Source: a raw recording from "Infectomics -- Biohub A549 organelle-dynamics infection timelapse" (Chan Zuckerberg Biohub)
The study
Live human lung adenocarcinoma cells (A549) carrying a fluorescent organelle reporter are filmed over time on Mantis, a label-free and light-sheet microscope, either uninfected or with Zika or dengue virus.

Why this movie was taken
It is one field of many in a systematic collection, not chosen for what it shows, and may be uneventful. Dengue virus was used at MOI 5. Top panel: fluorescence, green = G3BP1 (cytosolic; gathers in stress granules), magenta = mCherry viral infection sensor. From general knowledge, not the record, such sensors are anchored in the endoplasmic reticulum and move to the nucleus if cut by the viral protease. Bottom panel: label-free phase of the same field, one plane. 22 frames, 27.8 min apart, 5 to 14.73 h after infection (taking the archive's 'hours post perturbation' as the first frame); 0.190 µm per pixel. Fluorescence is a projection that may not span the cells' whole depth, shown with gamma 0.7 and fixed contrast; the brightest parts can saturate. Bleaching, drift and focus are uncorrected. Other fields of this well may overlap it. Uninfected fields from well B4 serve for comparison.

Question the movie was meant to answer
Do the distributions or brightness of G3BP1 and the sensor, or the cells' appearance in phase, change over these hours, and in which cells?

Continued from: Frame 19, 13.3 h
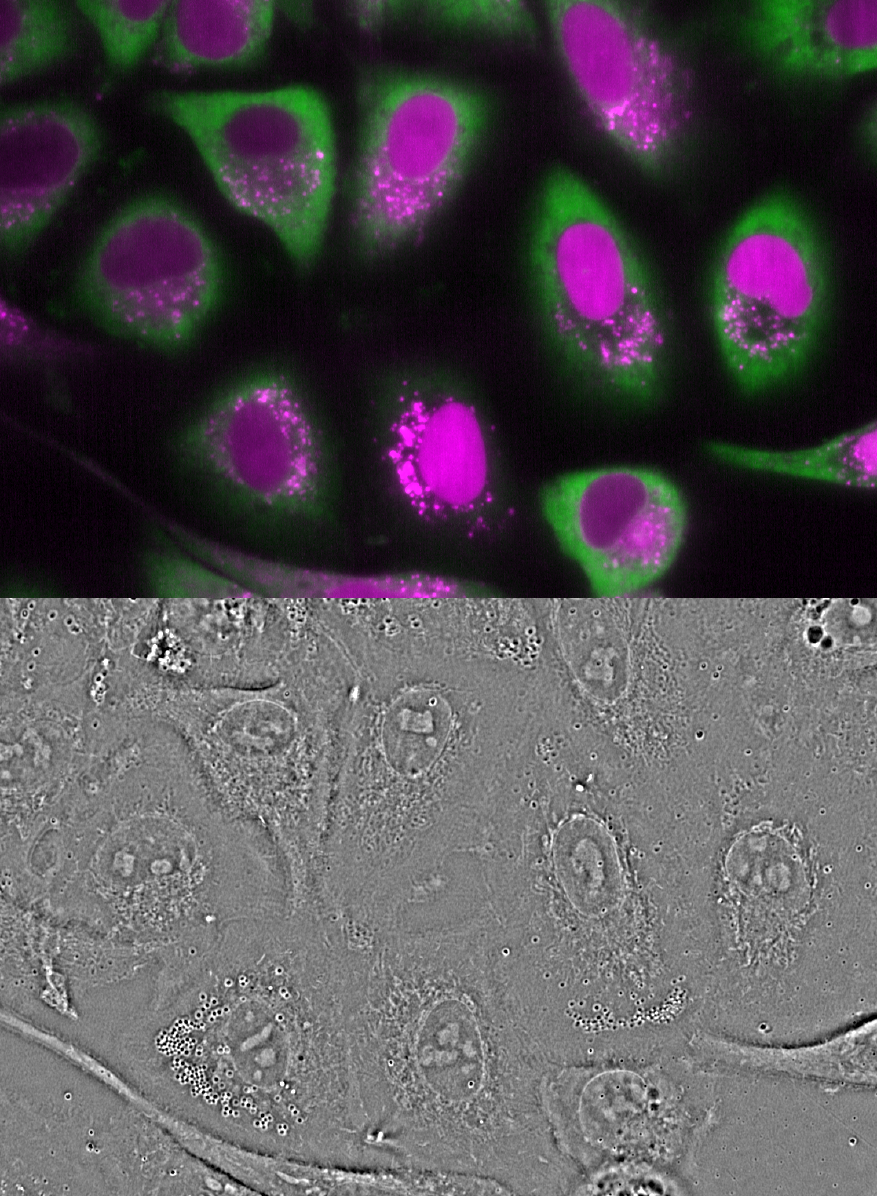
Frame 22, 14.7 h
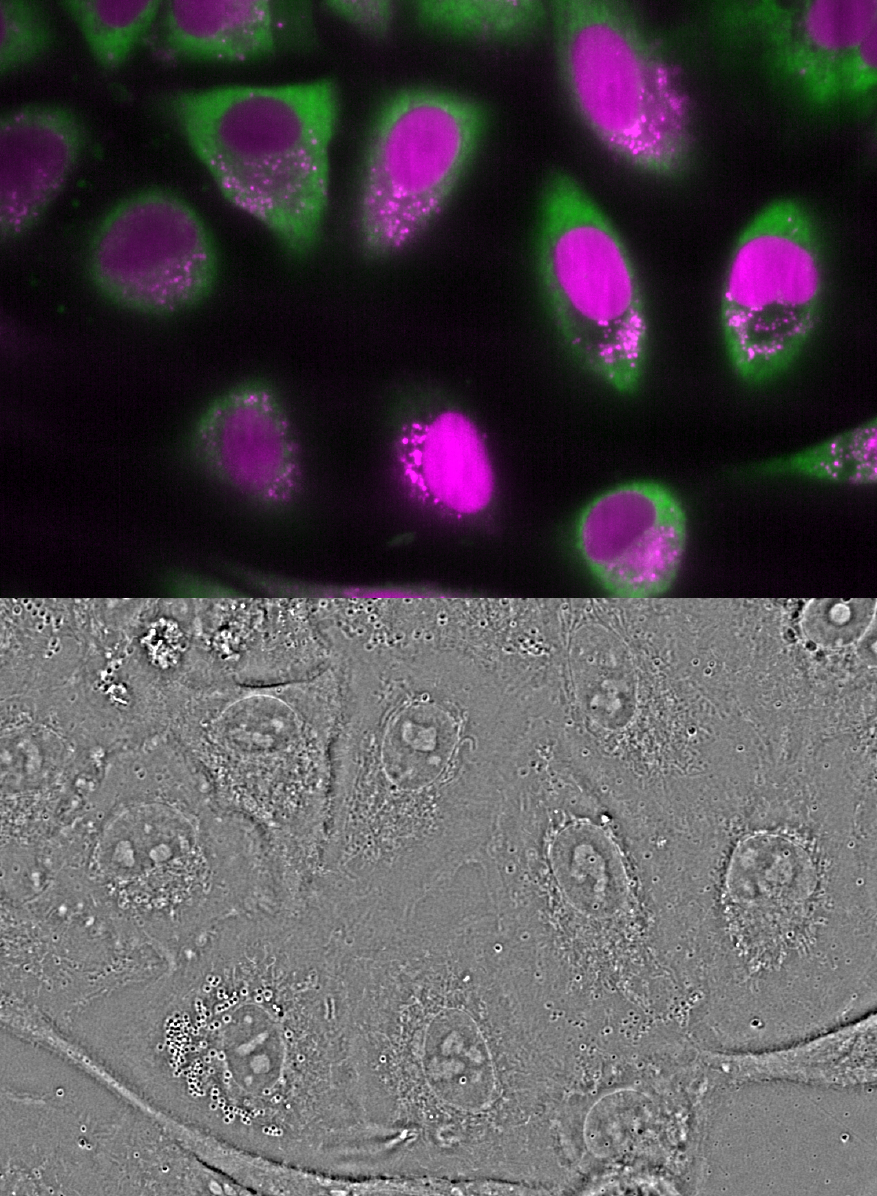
The central lower cell remains the strongest candidate for dengue protease activity: its nuclear mCherry reaches the ceiling of the display between 13.8 and 14.7 h, so any further gain is hidden. The two large cells at right and the upper central cell keep strong nuclei with little more rise, while a cell at the upper edge gains by nearly a third. The triangular, left-hand and G3BP1-rich nuclei stay much dimmer. In uninfected fields of the same series the nuclei remain dim to the end, the brightest measured at less than half the level of these strong ones. That makes virus-dependent sensor cleavage the best explanation and baseline leakage a poor one.

Between 14.3 and 14.7 h the puncta thin out and G3BP1 draws in around nuclei across many cells at once, although phase shows them still spread. A focal shift explains this better than lysosomes emptying or cells contracting, and it may affect the last nuclear values.

G3BP1 remains diffuse in the bright-nucleus cells to the end, so no sustained stress-granule response appears. The G3BP1-rich cell retracts its left corner and rounds beside the remains. The droplet crescent beneath the left-hand large cell scatters, probably by transport or reshaping of the thin cytoplasm.

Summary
These A549 cells keep crawling, reshaping and moving organelles, while a subset steadily accumulates mCherry in the nucleus. Dengue RNA is translated at the ER, where its protease can cut a suitable membrane-anchored sensor and free mCherry to enter the nucleus. At 5.0 h nuclei are dim and most sensor sits in perinuclear puncta. By 7.8 h the right-hand large, central lower, lower-right droplet-rich and pointed lower-edge cells have gained clearly. By 14.7 h the central lower cell, the two large cells at right, the upper central cell and one at the upper edge have risen about four- to eight-fold, the brightest limited by the display ceiling. A right-edge cell enters view with a bright nucleus. The triangular, left-hand, lower-left droplet-rich and G3BP1-rich nuclei remain much dimmer, with most of their smaller gain after 12 h.

G3BP1 stays mostly diffuse. Foci in a right-edge cell at 10.1 to 10.6 h are out of view by 11.0 h, and an upper-right cell is speckled only at 12.4 to 12.9 h. The droplet-rich cell collapses at about 8.2 h, probably by apoptosis, and the pointed lower-edge cell is probably lost in the same mass by 9.2 h. A cell at the upper edge most likely divides between 9.6 and 10.6 h.

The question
Yes for the sensor. Nuclear mCherry rises selectively and progressively, whereas nuclei in three uninfected fields stay dim to 14.7 h, the brightest measured below half the level of the five strong nuclei here. Two other dengue-exposed fields of the same well also gain bright nuclei. The course resembles another ER-anchored dengue reporter, which began entering nuclei at about 8 h and reached half its maximum near 14 h (PMC9640912). mCherry can also reach nuclei through autophagy in other cells (PMC13399571), but uninfected cells with similar puncta do not show the gain. Infection was not confirmed by a viral stain, and expression may set how bright each nucleus becomes.

G3BP1 shows no sustained condensation, including in bright-nucleus cells. This need not mean that translation is untouched, because dengue and related flaviviruses can block stress-granule assembly (PMC6613768). G3BP1 brightness varies with shape and focus, so changes in protein amount cannot be judged. Phase shows motility, a division and the collapse, but no appearance that reliably separates bright-nucleus cells from dim ones. Both the collapsed cell and the pointed cell beside it had gained nuclear mCherry beforehand, so a link to infection is possible, but two cells cannot establish it.

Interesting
1. The right-hand large cell develops a juxtanuclear zone poor in G3BP1, bordered by puncta and an indented nucleus, from about 9.6 h; its left neighbour shows a fainter patch by 12.4 h. The dimmer-nucleus triangular and G3BP1-rich cells have such patches too, which favours Golgi or clustered vesicles over viral replication membranes. I am moderately sure of the zone and unsure of its identity. Double-stranded RNA, NS3, ER and Golgi staining, or correlative electron microscopy, would distinguish them.

2. Droplets stay clustered in the dimmer-nucleus lower-left cell but scatter near the bright-nucleus left-hand large cell by 14.7 h. Dengue promotes autophagic use of lipid droplets in other cells (PMC3185800), but transport or focus could explain this. Confidence is low. Lipid dye with autophagy inhibitors, compared across infected and uninfected cells, would test it.

3. The G3BP1-rich cell gains a vacuole beside the remains at 11.5 h, still visible about an hour and a half later, perhaps by engulfing debris, which might also carry virus. Confidence is low because overlap is possible. Three-dimensional imaging with pH-sensitive labelled debris and a viral marker would test uptake and transfer.

